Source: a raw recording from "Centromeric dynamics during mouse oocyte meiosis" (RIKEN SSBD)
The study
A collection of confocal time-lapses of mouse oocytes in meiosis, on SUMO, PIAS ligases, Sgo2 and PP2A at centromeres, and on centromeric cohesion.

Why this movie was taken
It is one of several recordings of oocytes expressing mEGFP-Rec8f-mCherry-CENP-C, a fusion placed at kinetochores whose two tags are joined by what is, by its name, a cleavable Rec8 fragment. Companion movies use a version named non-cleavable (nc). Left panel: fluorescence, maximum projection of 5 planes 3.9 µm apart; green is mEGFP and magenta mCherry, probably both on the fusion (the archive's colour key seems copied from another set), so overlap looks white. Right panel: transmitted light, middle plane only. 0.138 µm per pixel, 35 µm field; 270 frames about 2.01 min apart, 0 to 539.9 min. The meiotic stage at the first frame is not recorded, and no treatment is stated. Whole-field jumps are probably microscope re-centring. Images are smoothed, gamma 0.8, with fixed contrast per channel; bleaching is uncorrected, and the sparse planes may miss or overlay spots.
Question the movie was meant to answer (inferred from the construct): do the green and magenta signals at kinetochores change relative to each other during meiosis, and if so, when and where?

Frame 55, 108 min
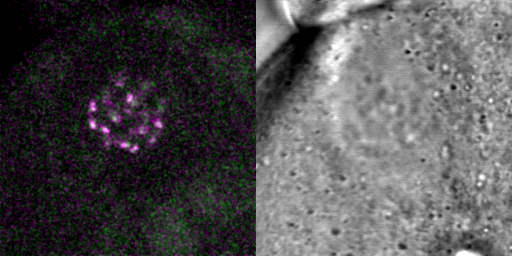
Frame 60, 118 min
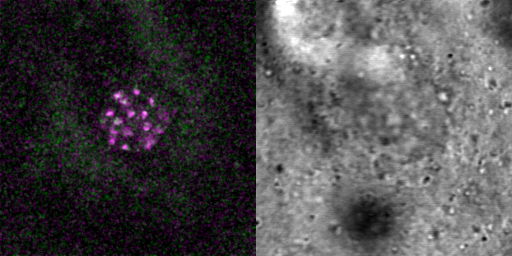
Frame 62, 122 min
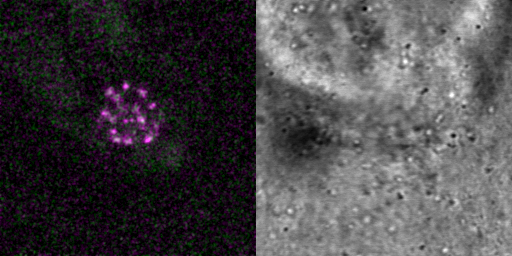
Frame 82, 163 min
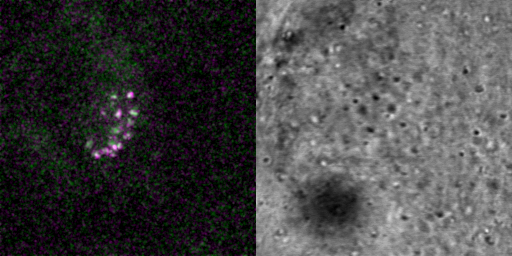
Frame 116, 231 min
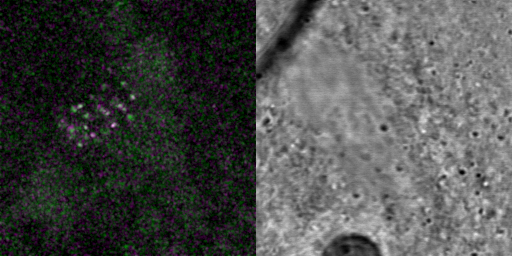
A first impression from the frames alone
Cut, mCherry-bearing fusion may be actively removed from kinetochores after anaphase I. The frames show mCherry-dominated kinetochores at 122-153 min, then dim foci with balanced tags by about 185-199 min; the notes record mCherry falling more than mEGFP between about 165 and 185 min. In the non-cleavable companion both tags fade together, so the extra mCherry loss may belong to cut fusion. Established: separase cleavage leaves a new N-terminus on the C-terminal Rec8 piece, and cleaved Rec8 can be an Arg/N-degron substrate in mammals. By its name order, the fusion would leave Rec8 C-fragment-mCherry-CENP-C with such an N-terminus. Inference: the cut molecule could be degraded or extracted, vacating sites for uncut fusion, so the sensor resets itself. Simple exchange with uncut fusion would look similar.

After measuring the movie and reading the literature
Cut sensor rebalances; selective mCherry removal not shown
In two of two oocytes that divided with the cuttable sensor, kinetochores regained balanced green and magenta after anaphase I, but their overall magenta loss was about the same as in the one dividing oocyte whose sensor cannot be cut, so selective removal of the cut part is not shown.

When separase fires at anaphase I, this kinetochore sensor loses its green half and turns magenta; by prometaphase II it is balanced again. The first reader proposed that the cut, mCherry-bearing half is actively removed at frames 83-100. The experiments that could prove a mechanism (photobleaching recovery, translation block, Ate1 loss, stable N-terminus) cannot be done on these files, and only one non-cleavable oocyte that I opened divides.

The switch and return are real: mCherry/mEGFP runs 0.98, 2.26, 1.00 in the main oocyte and 0.94, 2.18, 0.99 in L11, 2 of 2 dividing cleavable oocytes, and there is no switch in nc L3. Most of the return precedes frame 83.

What happens at 83-100 is mainly a joint loss. As chromosomes scatter, both tags dim in 3 of 3 dividing oocytes. mCherry falls to 0.64 and 0.56 with the cleavable sensor and 0.50 without cleavage. Over the whole passage mCherry loss is the same per kinetochore spot, 0.53 and 0.46 against 0.51, while mEGFP ends at 1.18 and 0.96 against 0.42. This meets the reader's own refuting condition. Uncut fusion must have arrived, since losing cut molecules cannot keep green up. CENP-C is mobile outside mitosis in cultured cells and separase is re-inhibited after anaphase I; exchange between divisions is therefore my inference, at 60%.

One measurement goes against a simple green return. In the first stage-matched interval mCherry falls to 0.83 and 0.80 in the two cleavable oocytes and stays at 1.02 in the control, while green rises only to 1.07 and 1.16 against 1.06. Early rebalancing is thus at least as much mCherry loss as green gain; green rises mainly later, reaching about 1.5-fold. By cluster totals only about 30% of the lost cut pool is replaced. Faster loss of cut fusion would explain this, as would exchange with decay of free fragment, a more gradual joint drop in those oocytes, or overlap in the compact cluster. I give selective removal 20%.

Could processing have made it? The maximum projection of planes 3.9 µm apart, crowding, saturation and unmeasured display offsets can alter absolute falls in each tag, including part of the joint drop; they cannot readily produce a ratio change seen only with the cleavable sensor. Landmarks for stage matching were set by eye and curve.

The nearest opened paper, PMC12017502, shows the same colour switch on histone sensors in mouse oocytes. The likely source, Ding et al. 2018, could not be read. What may be new is only the rebalancing at kinetochores, chiefly a caution that this sensor's ratio forgets cleavage within about 90 min.

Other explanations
A. Active removal or N-degron turnover of cut fusion, with refilling (reader's idea): about 0.2. For: early mCherry x0.83 and 0.80 in 2 of 2 cleavable against 1.02 in 1 of 1 nc, in all three estimators (spot, total, top). Against: in the stated window nc loses as much or more mCherry; whole-passage mCherry loss is equal or greater in nc; removal cannot itself raise mEGFP. Passive exchange followed by decay of free fragment looks the same.
B. New synthesis with mEGFP maturing before mCherry: about 0.3 as contributor. Against: nc M/G falls only about 5% in the same stage.
C. Bleaching: about 0.05. It cannot raise mEGFP or give a step drop, and nc M/G stays level.
D. Focus, overlap or saturation: about 0.3 as contributor to the early mCherry fall and the joint drop. It cannot alone shift M/G from 2.3 to 1.0, since both tags share planes; mCherry saturation (about 16 pixels per frame in L12, 47 in L11) would understate the loss.
E. Oocyte-to-oocyte variation in when the joint drop begins (gradual in L12 and L11, abrupt in nc L3): about 0.3 as contributor to the early mCherry difference. Late mCherry at frames 140-149 varies widely anyway: x0.56, 0.29, nc 0.50.

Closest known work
Nearest opened: PMC12017502, H2B-mCherry-Scc1-eGFP and H2B-Rec8 separase sensors in mouse oocytes: same yellow-to-red switch as eGFP leaves. It differs in using histone, not CENP-C; no sensor reset in the passages read. What is left as new is only the return to balance at kinetochores, which may already be in the unread source.
PMC12436617 (opened): chromosome-localised Scc1 sensor; separase re-inhibited by cyclin B1-Cdk1 after anaphase I; no kinetochore turnover in passages read.
PMC9656630 (opened): review; separase active in MI, then inactivated.
PMC8942963 (opened): CENP-C mobile in interphase, less in mitosis (DT40; cites similar human data); not meiosis, no sensor.
PMC8629431 (opened): centromeric REC8 cleavage in mouse oocytes; no such sensor in the passages found.
Rec8 C-fragment as Arg/N-degron substrate (J Biol Chem 2016, from memory): not found by searches 11, 21, 25; not opened; a lead only.

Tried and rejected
- Selective mCherry loss at 83-100: came out against.
- My first reading, that the rebalancing is mostly a green return: narrowed. With matched intervals early mEGFP gain (x1.07, 1.16) is close to control (1.06) and mCherry loss contributes more; earlier windows were longer in cleavable (20-22 frames) than in nc (14 frames).
- Polar-body kinetochores of L12 as internal comparison: M/G 1.24 [0.96-1.61], 13 spots, against 0.92; inconclusive.
- L9, 160210_L4, nc L7 as replicates: no anaphase.
- Estimator dependence: early mCherry fall 13-33% depending on estimator and interval; replaced fraction 28-65%.
- Not tested: nc L6 and nc L2 (five-movie limit); any perturbation.

